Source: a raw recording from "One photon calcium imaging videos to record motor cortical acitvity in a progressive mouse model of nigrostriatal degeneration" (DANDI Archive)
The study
The authors image the primary motor cortex (M1) repeatedly in freely moving MitoPark mice, which gradually lose nigrostriatal dopamine neurons, and in controls, during a reach-to-grasp task. They ask how cortical activity and skilled movement change as striatal dopamine declines.

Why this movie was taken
It is one of many recordings made across animals and ages, and was not chosen for what it shows. This is control mouse ncb2061 at the 20-week age point. Virally delivered CaMKII-GCaMP6f reports calcium in excitatory neurons, listed here as layer 5 corticospinal cells, seen from the side through a prism lens with a head-mounted one-photon microscope. Left: fluorescence, with out-of-focus glow; vessels look dark. Right: local change from baseline (dF/F minus its 25 px blur, which removes field-wide changes; each pixel zeroed at its 25th percentile), from -0.5% (black) to +6.7% (white); vessel edges can also show with motion or width changes. The 59.45 s excerpt has 171 frames, each averaging 7 raw frames taken at 20 Hz (about 0.35 s), so fast events are blurred. No motion or bleaching correction was applied. Reach times, scale and orientation are not given.

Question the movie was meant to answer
Which cells in this M1 field change in calcium during the session, when, and are the changes shared between cells?

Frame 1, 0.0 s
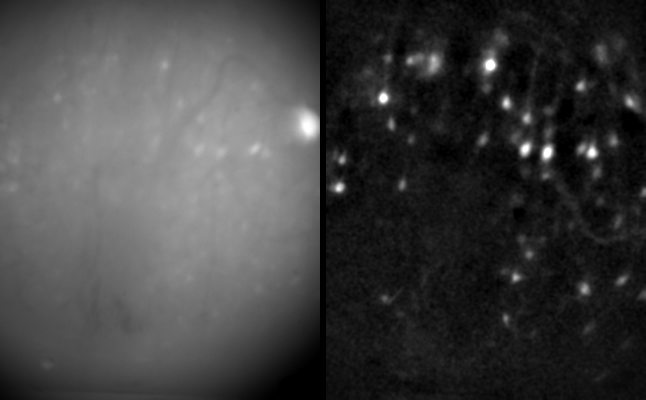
This is a side view through the motor cortex of a control mouse, whose dopamine supply should be intact. The labelled excitatory neurons, listed as layer 5 corticospinal cells, send motor commands toward the spinal cord. When such a neuron fires, voltage-gated channels admit calcium, which binds GCaMP6f and brightens it; the signal outlasts the spikes by hundreds of milliseconds, so each bright soma reports recent firing, most strongly bursts. The recording asks which neurons become active during the session, and whether they do so singly or as ensembles driven by shared thalamic, cortical or neuromodulatory input.

At the outset a sizeable subset is already above its own baseline. Some two dozen or more compact somata stand out, most densely in a band across the upper half of the field, with a few strongly elevated and many modestly so, while the lower half holds fewer active cells. A faint thin process rising from one soma is probably its apical dendrite; the longer curved line lower down could be a neurite or a vessel edge. The brightest body in raw fluorescence has no matching strong rise, so brightness there probably reflects indicator load rather than firing. This co-activity suggests a shared drive, perhaps movement-related, but one frame cannot show whether the cells rose together.

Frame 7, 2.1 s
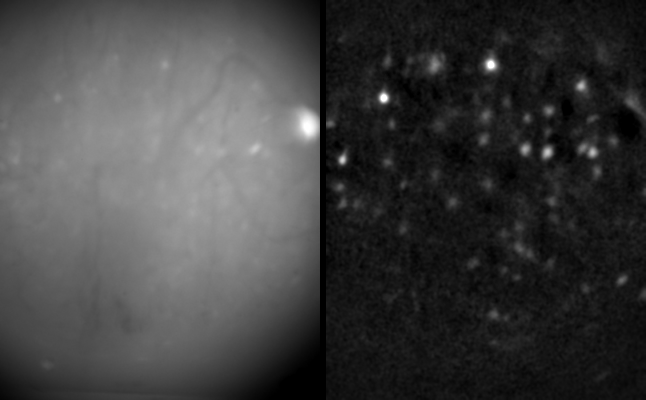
The ensemble that was active at the start is winding down, while a few other neurons take their own turns. Many upper-band somata and several deeper ones dim over about two seconds, as expected if their firing fell and calcium was pumped out. Their shared decline suggests a common input has waned, though the rise happened before the recording. The fade is not universal: two upper somata stay near the display ceiling, so they probably keep firing, although clipping could hide a partial drop.

Meanwhile two previously quiet mid-field cells brighten by 0.7 s and then fade, and a soma at the left edge strengthens around 1.4 s as its neighbour weakens. Activity is therefore partly shared and partly cell-specific.

The curved line is better read as a vessel: it has lost its bright trace and now looks dark in raw fluorescence. That change hints at slight tissue or focus movement, so the faintest new spots are uncertain.

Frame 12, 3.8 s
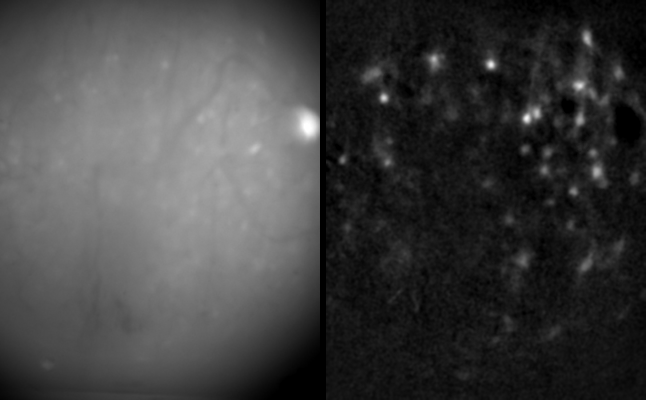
Activity passes from the fading ensemble to a new group of neurons rather than simply stopping. Many cells bright at 2.1 s keep dimming, including the prominent mid-right pair. The two persistent upper somata also weaken, most clearly the left one, so their firing has probably dropped too.

Recruitment comes in steps. At 2.4 s a left-side soma brightens along with a few cells below the mid-right pair, one of which peaks near 3.1 s. At 3.5–3.8 s, two adjacent somata in the upper right rise together while several neighbours strengthen. The adjacent pair also brightens in raw fluorescence, supporting a real calcium rise. Such staggered, overlapping groups could reflect input shifting between subnetworks, perhaps as behaviour changes, but reach times are unknown.

Not all the late signal need be firing: broad patches and streaks appear as the region at the very bright body darkens further, suggesting tissue or focus movement. The compact somata are therefore the safer evidence.

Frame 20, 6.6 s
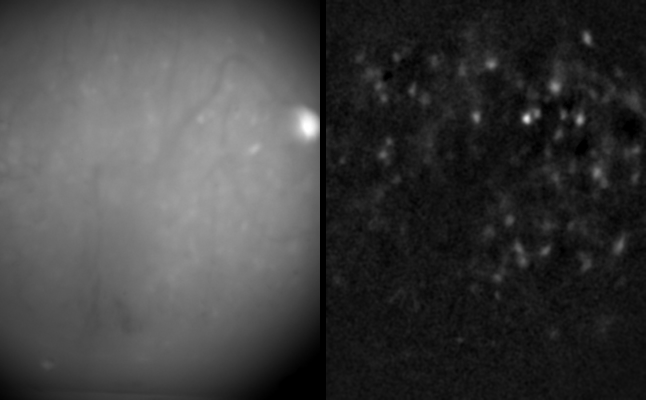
Recruitment first builds to a peak near 4.5–4.9 s and then thins, with neighbouring neurons again keeping their own timing. The adjacent upper-right somata are joined by a third to their right, and all three sit at or near the display ceiling at about 4.5 s; the third also shows in raw fluorescence, supporting real calcium entry. One of the adjacent pair weakens from 5.2 s and has lost nearly half its signal by 6.3 s, as has the third cell, while the partner stays strong through 6.6 s. So even neighbours that rose together do not decay in step. One cell remaining bright for almost 3 s probably reflects continued firing, since GCaMP6f should decay sooner after a single brief burst.

Other cells respond more briefly. Two deeper mid-right somata and a cluster on the left strengthen around 4.5–5.2 s, then fade. A new upper-right soma is bright at 6.3 s, and another appears in mid-field at 6.6 s. Meanwhile the upper-left group declines, leaving weaker, more dispersed activity. Overlapping inputs with cell-specific firing could explain this, though no behaviour is available to align it.

The oblique beaded streak at 5.2–5.6 s could be a dendrite, but a vessel edge is also possible. By 6.6 s the dark zone at the very bright body has partly recovered, suggesting the tissue or focus has shifted again, so the faint late spots remain uncertain.

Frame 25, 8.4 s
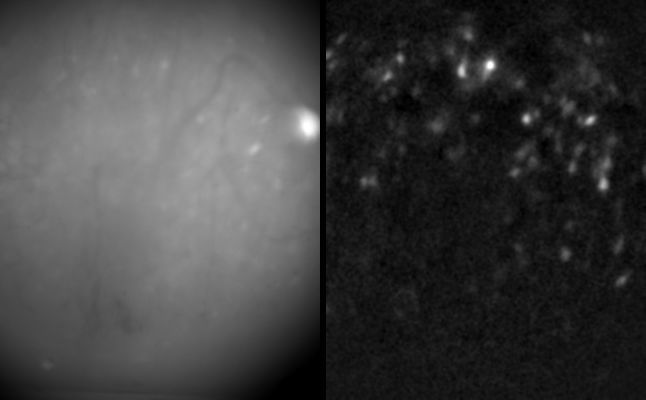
The network moves from a dispersed lull into a new wave of recruitment, led by two neighbouring somata in the upper middle of the field. One climbs from 7.3 s and reaches the display ceiling by 7.7–8.0 s. The other joins at about 7.7 s with a thin process extending upward, probably its apical dendrite filling with calcium. Both also brighten in raw fluorescence, supporting real, probably sustained firing.

Recruitment then spreads: a right-side soma and a small left cluster strengthen by 8.0 s, upper-left cells rebuild, and several mid-right cells rise together at 8.4 s. Meanwhile the mid-field soma from 6.6 s and several deeper cells fade, while the brighter of the earlier adjacent pair stays elevated. This combination fits shared input reaching overlapping subsets, with cell-specific timing, though nothing links it to a reach.

The bright mid-right body, dark at 7.0 s, recovers from about 7.7 s. It stays in place and its width barely changes as it brightens, so it is probably a neuron whose own calcium is rising with the wave, rather than a sign of focus shift.

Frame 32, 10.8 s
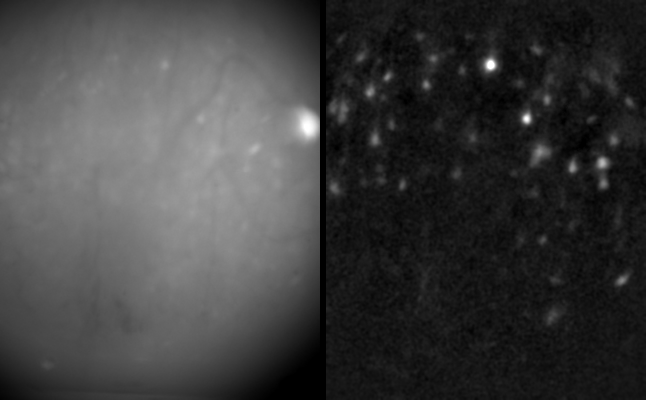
The wave breaks up into a handover: many of its first participants fall silent while other neurons are recruited, and a few fire on. The two upper-middle neurons that led together now separate. The left one fades after 9.1 s, whereas its partner stays near the display ceiling, so shared onset again does not mean shared duration. More than 3 s of elevation suggests repeated spiking. A soma below it also persists and brightens at 10.8 s.

The right-side soma peaks around 8.7–9.1 s and then decays, as does the small left cluster. From 9.8 s, scattered cells on the left strengthen, reaching the left edge by 10.8 s, along with a few deeper right-side cells. In the stacked mid-right pair, the upper soma overtakes the lower. This staggered turnover fits changing input to overlapping subsets, perhaps as behaviour moves on.

The broad mid-right patch that appears by 9.8 s is probably overlapping or out-of-focus cells and neurites, rather than one soma.

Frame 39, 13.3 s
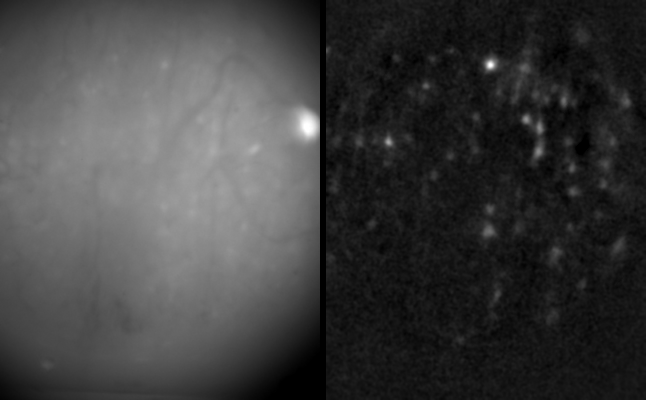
The wave that was handing over now mostly dies away, leaving one persistently active neuron and a sparse set of later recruits. Left-side somata and the stacked mid-right pair dim together, mainly between 11.2 and 12.6 s, consistent with lost shared drive. The upper-middle soma stays strongly elevated, weakening only slightly by 13.3 s; more than 5 s of signal points to continued spiking. Its lower companion fades gradually.

A few cells rise as the others fall: a left-side soma builds from 12.6 to 13.3 s, and two deeper mid-field somata are visible by 12.9–13.3 s. The broad mid-right patch elongates and then resolves into two stacked bright spots, supporting overlapping sources rather than one soma.

The bright mid-right body also declines, leaving a dark spot from about 11.9 s. It loses signal without moving or broadening appreciably, so its own calcium has probably sunk below its reference level as its firing fell; this is no sign of synaptic inhibition. Streaks that appear in the upper right by 12.9 s could still be vessel edges or blurred neurites, so they and the faintest spots are weak evidence of firing.

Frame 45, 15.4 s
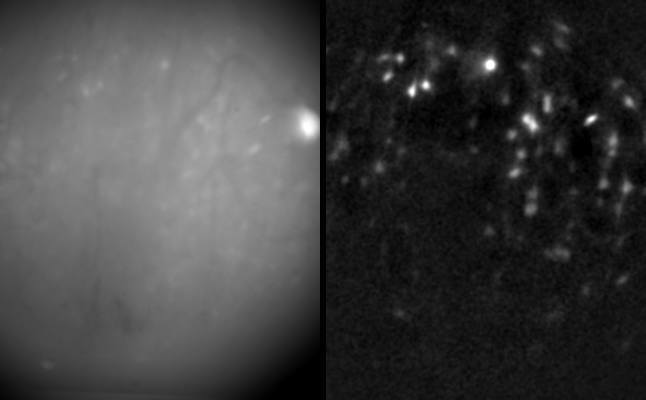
A new wave of recruitment ends the lull, and this time the cells rise nearly together in separate parts of the field. The persistent upper-middle soma weakens until about 14.0–14.3 s, then climbs back to the display ceiling by 15.0–15.4 s. Its firing was therefore probably modulated and then boosted, rather than steady. In the upper left, one soma leads at 14.7 s, and its neighbour catches up by 15.4 s as three nearby cells strengthen. The mid-right pair, several cells below it and an elongated right-side body rise mainly from 15.0 s. Upper-left cells and the right-side body also brighten in raw fluorescence, supporting real calcium entry.

Meanwhile the left-side soma and the two deeper mid-field somata fade. This selective, near-synchronous rise suggests shared input to a distributed subset, perhaps movement-related. The darkening between active clusters may come from background subtraction, so it is not evidence of inhibition. The upper-right streaks fade before the wave peaks, so they do not account for it.

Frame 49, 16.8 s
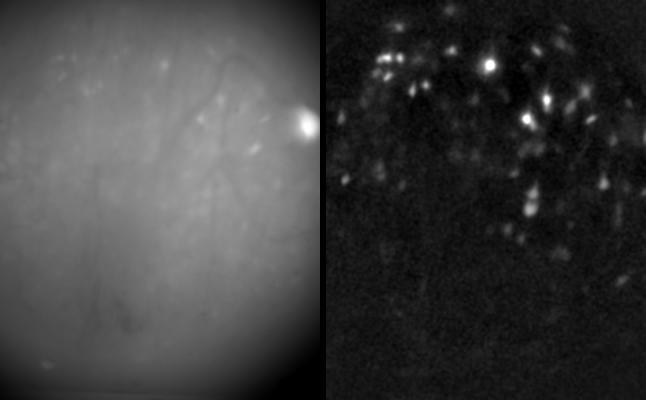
The wave does not collapse all at once; its members part ways, so the shared onset again gives way to cell-specific firing. The upper-middle soma stays at the display ceiling, probably spiking repeatedly. In the upper left, the two neurons that led the wave fade from about 16.1 s, while the row of somata just above them strengthens through 16.8 s. The mid-right pair also splits: its upper member stays bright as its partner weakens, and the small cells below them mostly decay.

Other cells join late. An elongated body above the pair brightens from 16.1 s into a compact soma that also stands out in raw fluorescence, supporting real calcium entry. The lower stacked pair climbs more gradually, perhaps through accumulating spikes.

The bright mid-right body, dark while the wave rose, brightens by about a quarter between 16.1 and 16.8 s without moving or widening appreciably. It therefore looks like another late recruit, and a focus shift is a weaker explanation for the elongated body's change of shape, which may reflect overlapping cells. This fits a common drive fading while different inputs start or keep some neurons firing.

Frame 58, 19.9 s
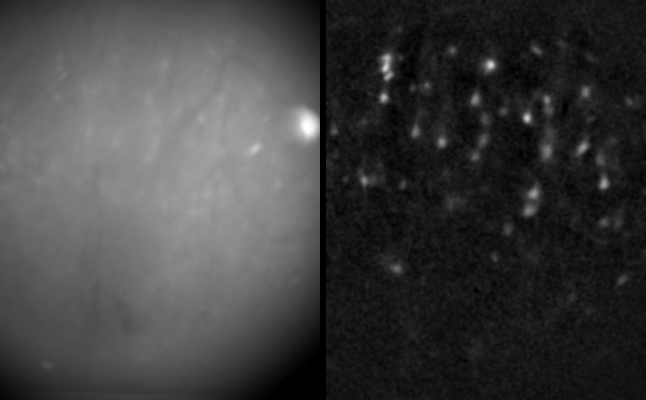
The ensemble that rose together near 15 s is giving way to a new, more dispersed set of neurons, deeper in the upper band. The upper-middle soma holds the display ceiling until about 19.2 s and then drops, and both mid-right partners fade, so their firing has probably slowed. In the upper left, the horizontal row dims unevenly as adjacent somata below it strengthen from 18.2 s, shifting the active group into a short vertical column.

Mid-field cells join in steps: one soma and a deeper partner at 18.2 s, then two more by 19.6 s. The deeper partner has a faint upward extension, perhaps an apical dendrite, although later beads suggest overlapping cells. A right-side soma and a mid-right body also build, while a lower-left cell responds only from 17.8 to 18.9 s. Such turnover fits changing input to overlapping subsets.

Faint curved lines at 19.6 s resemble vessel edges, so slight movement makes the elongated late signals less certain than the compact somata.

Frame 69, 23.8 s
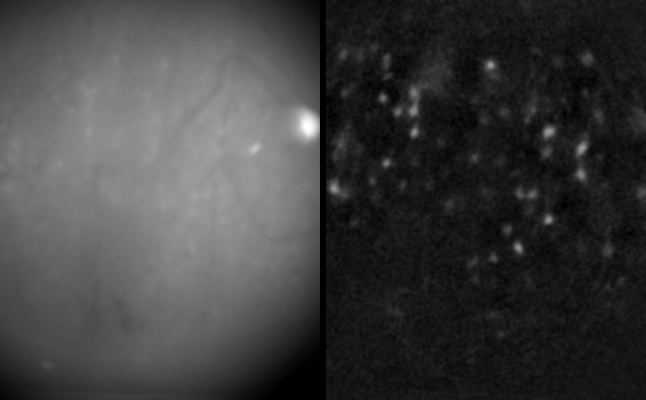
Activity keeps turning over through small, overlapping groups, with no field-wide wave. The upper-left column fades by 21.3 s, partly recovers around 22.4–23.1 s, then weakens again, so its cells probably receive renewed drive rather than one prolonged input. A right-side soma flares at 20.6 s and largely decays within about a second, while three deeper cells appear together. Two of these stay active, but the leader changes: one dominates from 21.3 s and its deeper neighbour is stronger at 23.8 s.

A left-of-centre soma brightens sharply by 22.4 s, with a faint upward process that is probably its apical dendrite, as several left-side cells join. The blurred mid-right column also resolves into two bodies. The upper-middle soma recovers near 21.7 s before fading, again suggesting modulated firing.

At 23.8 s, spots line up above the dimming left-of-centre soma. They could be separate neurons or dendrite segments. The diffuse glow nearby and a clearer vessel in raw fluorescence suggest some focus shift.

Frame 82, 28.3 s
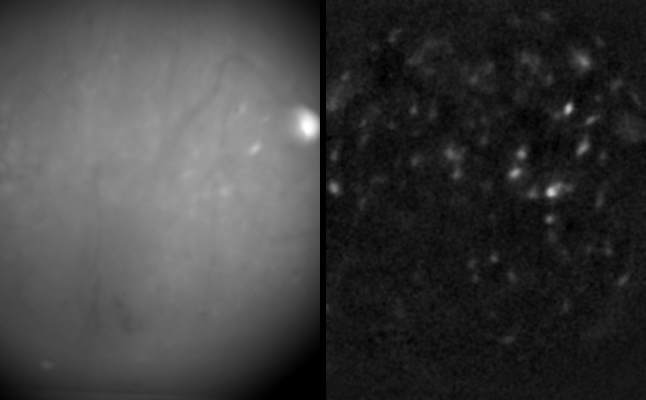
Activity passes from the column above the left-of-centre soma to neurons on the right, with individual cells again keeping their own timing. The column strengthens until about 25.5 s and is largely gone by 28.3 s. Near its peak, a thin oblique line joins its brightest body to the diffuse glow above, so part of this row is probably an apical dendrite rather than only separate cells.

On the right, one soma is at the display ceiling from 25.5 to 26.6 s and stays strong at 26.9 s, suggesting sustained firing. A soma just above it and a deeper right-side soma brighten with it, and at 25.5–26.2 s both extend long, thin processes upward, probably apical dendrites carrying calcium. An adjacent upper-right pair appears at about 25.5 s, but only one member remains prominent. As the sustained cell fades, the soma above it also dims, and a different cell touching it becomes the brightest at 28.3 s; this cell and the surviving pair member also brighten in raw fluorescence, supporting real calcium entry. Two mid-field somata join at 28.3 s. Close neighbours thus fire seconds apart rather than as a unit.

Deeper cells flare around 26.9 s, then wane. The widespread dimming at 27.6 s coincides with curved streaks, so movement may contribute.

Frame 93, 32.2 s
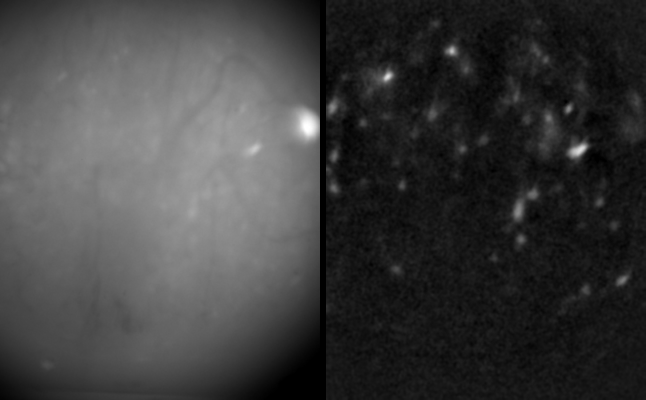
The network drops into a lull, then recruits a new distributed group led from the upper field. The mid-field pair and the bright mid-right soma fade step by step and are largely gone by 30.8 s, consistent with reduced firing and calcium clearance. Brief responders bridge the gap: a mid-field soma around 29.0–30.1 s, two deeper right-side cells at 29.7–30.1 s, and a few left-side cells near 30.8 s.

By 32.2 s two upper-left somata have brightened sharply after faint signs from 31.1 s. Both also show in raw fluorescence, supporting real calcium entry. An elongated mid-right signal, building since 30.8 s, sharpens into stacked bodies, probably overlapping neurons. Their different onsets but joint strengthening suggest converging input to separate subsets.

The oblique body on the right, the same bright mid-right body that darkened earlier, climbs steadily from 31.1 s and is close to the display ceiling by 32.2 s, while its neighbour above flares at 31.1–31.5 s and then dims. In raw fluorescence the oblique body stays in place as it brightens, so this is probably its own firing rather than movement; its dark rim is likely background subtraction. Dark streaks at 30.1 s make that moment's dimming less certain.

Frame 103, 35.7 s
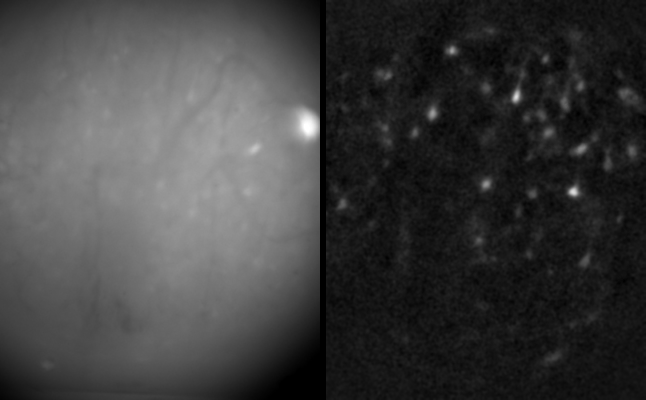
The group that began at 32.2 s grows into a broad wave within about a second, then thins into cells that keep their own timing. By 32.9–33.2 s, many upper-field somata rise together, including two neighbours left of centre and an upper-right soma, supporting shared drive to a distributed subset. Most have dimmed by 34.6 s. The left-of-centre neighbours then separate, the upper staying active as the lower fades, and the oblique body declines steadily.

Deeper cells follow in sequence: the lowest body of the mid-right chain peaks around 33.2–33.9 s, a mid-field soma responds briefly near 33.9 s, and its neighbour above stays active through 35.7 s. A deeper right-side soma appears by 34.6 s and strengthens, also showing in raw fluorescence.

One upper-field neuron dims, then brightens again at 35.7 s with a long upward process, probably its apical dendrite carrying calcium during renewed firing. Faint curved lines deeper down probably mark vessel edges, so slight movement makes the weakest late spots uncertain.

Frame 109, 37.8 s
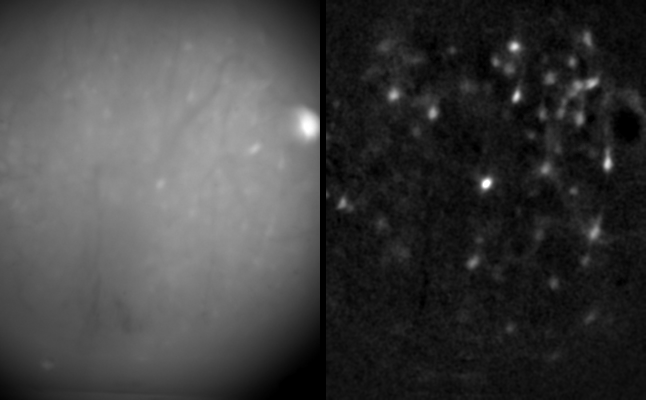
A new distributed group takes over within about a second, after a brief dimming around 36.4 s. The mid-field soma that was modestly active earlier jumps between 36.7 and 37.1 s and reaches the display ceiling. It also brightens in raw fluorescence, so a burst of spikes probably follows its weaker firing. A top soma, a right-side soma and a deeper right-side cell strengthen over the same period, and an upper-left soma joins by 37.8 s. This clustered recruitment suggests shared input, while the earlier deep right-side soma and upper-left cell fade.

The upper-field neuron brightens again at 36.7–37.4 s, then starts to weaken. Its process, and those above both right-side cells, run upward, strengthening the apical-dendrite reading and suggesting that the pial surface lies that way.

The dark spot at the very bright body reopens from 36.7 s as the upper vessel blurs. Tissue or focus movement may therefore contribute to the nearby upper-right streaks, but less plausibly to the mid-field soma's rise.

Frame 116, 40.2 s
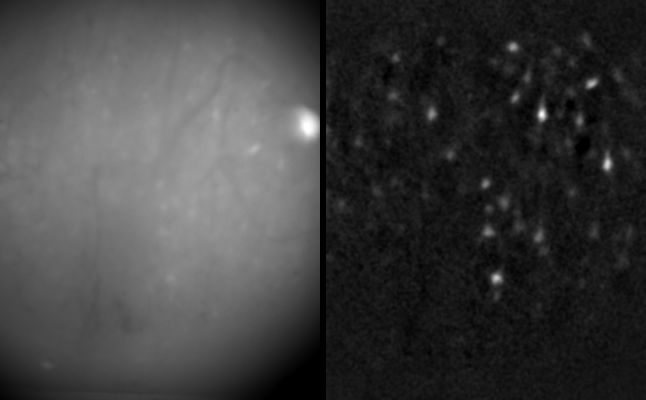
Activity moves deeper as the mid-field soma releases its lead to a small group below it. That soma stays at the display ceiling through 38.5 s, is falling by 39.2 s and has lost about half its signal by 40.2 s, as expected when strong firing stops and calcium is cleared. By 39.2 s several bodies below it are visible, including a triangular soma with a pyramidal outline. Most then hold or wane, whereas the deepest prominent cell climbs from 38.8 s to a peak at 39.9 s and is already falling at 40.2 s. It also shows in raw fluorescence, supporting real calcium entry in a brief burst.

In the upper right, two neighbours with upward processes brighten together by 38.1–38.5 s and both weaken. One then rises again to the display ceiling by 39.9 s while the other keeps fading, so shared recruitment once more gives way to cell-specific firing. The right-side soma stays active throughout.

The tissue shifts by only a small fraction of a soma's width around 39.2 s, too little to explain this handover between strong, compact cells, although the faintest new bodies remain less certain.

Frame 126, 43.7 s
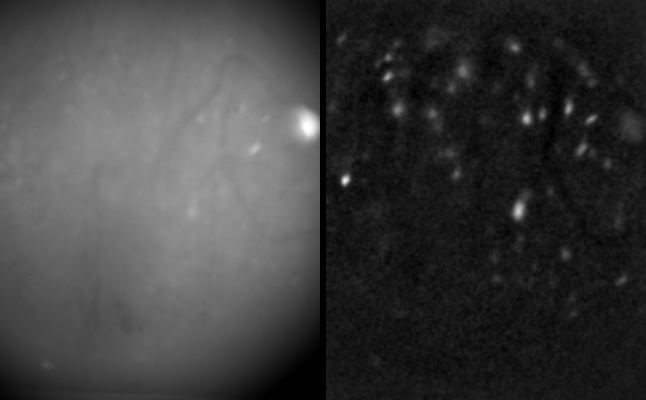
Activity leaves the deepest group and passes through the mid-field to the upper left and left edge, with cells joining in steps. The deepest cell fades within about a second as a mid-right soma flares at 40.9 s, and an upper-left neuron strengthens at the same moment. The mid-right soma then wanes while an elongated mid-field body below it builds by 42.0 s and stays active, suggesting repeated spiking. An upper-left cluster peaks around 42.3–42.7 s and partly fades, whereas a left-edge soma climbs close to the display ceiling by 43.4–43.7 s. The elongated body and left-edge soma also show in raw fluorescence, supporting real calcium entry.

In the upper right, the leading soma declines as its left neighbour rises. Both are visible at fixed positions, so this is a handover between cells, not displacement.

The bright mid-right body, dark at 40.6–41.3 s, brightens by about a quarter by 42.0 s without moving or widening appreciably, so it probably joins this recruitment rather than revealing a focus shift. The glow over the very bright body at 43.7 s is more likely optical.

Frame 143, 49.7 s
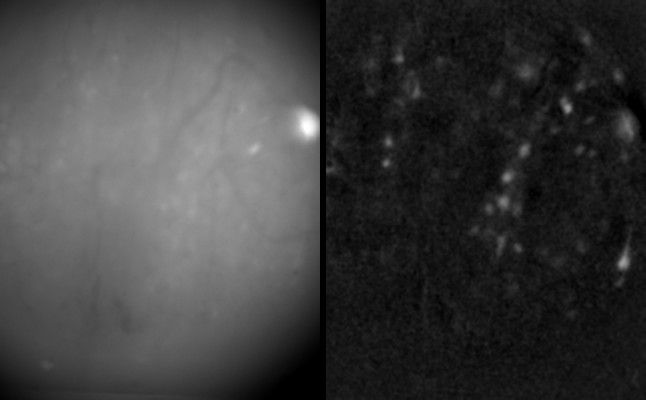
Activity moves through several short-lived groups before reaching a mid-field cluster and a deep right-edge neuron. The left-edge soma and most of the upper-left cluster fade by 44.8 s. The elongated mid-field body also dims, but rebounds at 45.8 s and then declines, so renewed firing is more likely than one prolonged event. Several right-side somata strengthen together at 45.8 s, suggesting shared input, then weaken unevenly by 48.6 s.

A left-side soma builds from 46.9 s and flares at 47.6 s with short radiating processes, probably proximal dendrites filling with calcium during a burst. It shows in raw fluorescence, then decays over about two seconds as a neighbour above it appears.

By 49.7 s, an oblique row of mid-field bodies has appeared together, and the right-edge soma brightens with a tapering upward process, probably its apical dendrite. The dark rim at the very bright body indicates movement, which may exaggerate the row's sudden appearance, although several of its bodies are faintly visible in raw fluorescence.

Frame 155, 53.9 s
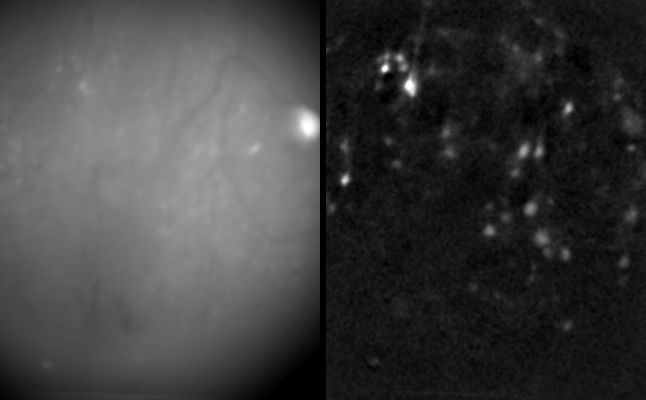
Activity leaves the oblique mid-field row and builds in the upper left, then a broader group joins within about a second. The row fades unevenly by 51.8 s as a triangular soma just below it rises, peaks near 52.5–52.8 s and wanes. Two deeper cells flare only around then. The right-edge soma peaks at 50.0 s and again near 52.1 s before fading, so it outlasts the row it appeared with.

In the upper left, one neuron rises in two steps. It climbs from 51.1 to 52.8 s, sags slightly, then jumps to the display ceiling at 53.9 s, suggesting moderate firing followed by a stronger burst. Its long process toward the presumed pial side, faint at 52.5 s and again visible at 53.9 s, is probably its apical dendrite. A ring of small bodies joins beside it: the one nearest the neuron leads at 51.4 s, and another takes over at 53.2 s; these also show in raw fluorescence, supporting real calcium entry. The dark spaces between them are probably background subtraction or a vessel, not inhibition.

By 53.9 s a left-edge soma and several mid-right cells strengthen, suggesting shared input. The bright mid-right body brightens with them while keeping its place and width, so it probably joins the group; a focus shift is a weaker explanation.

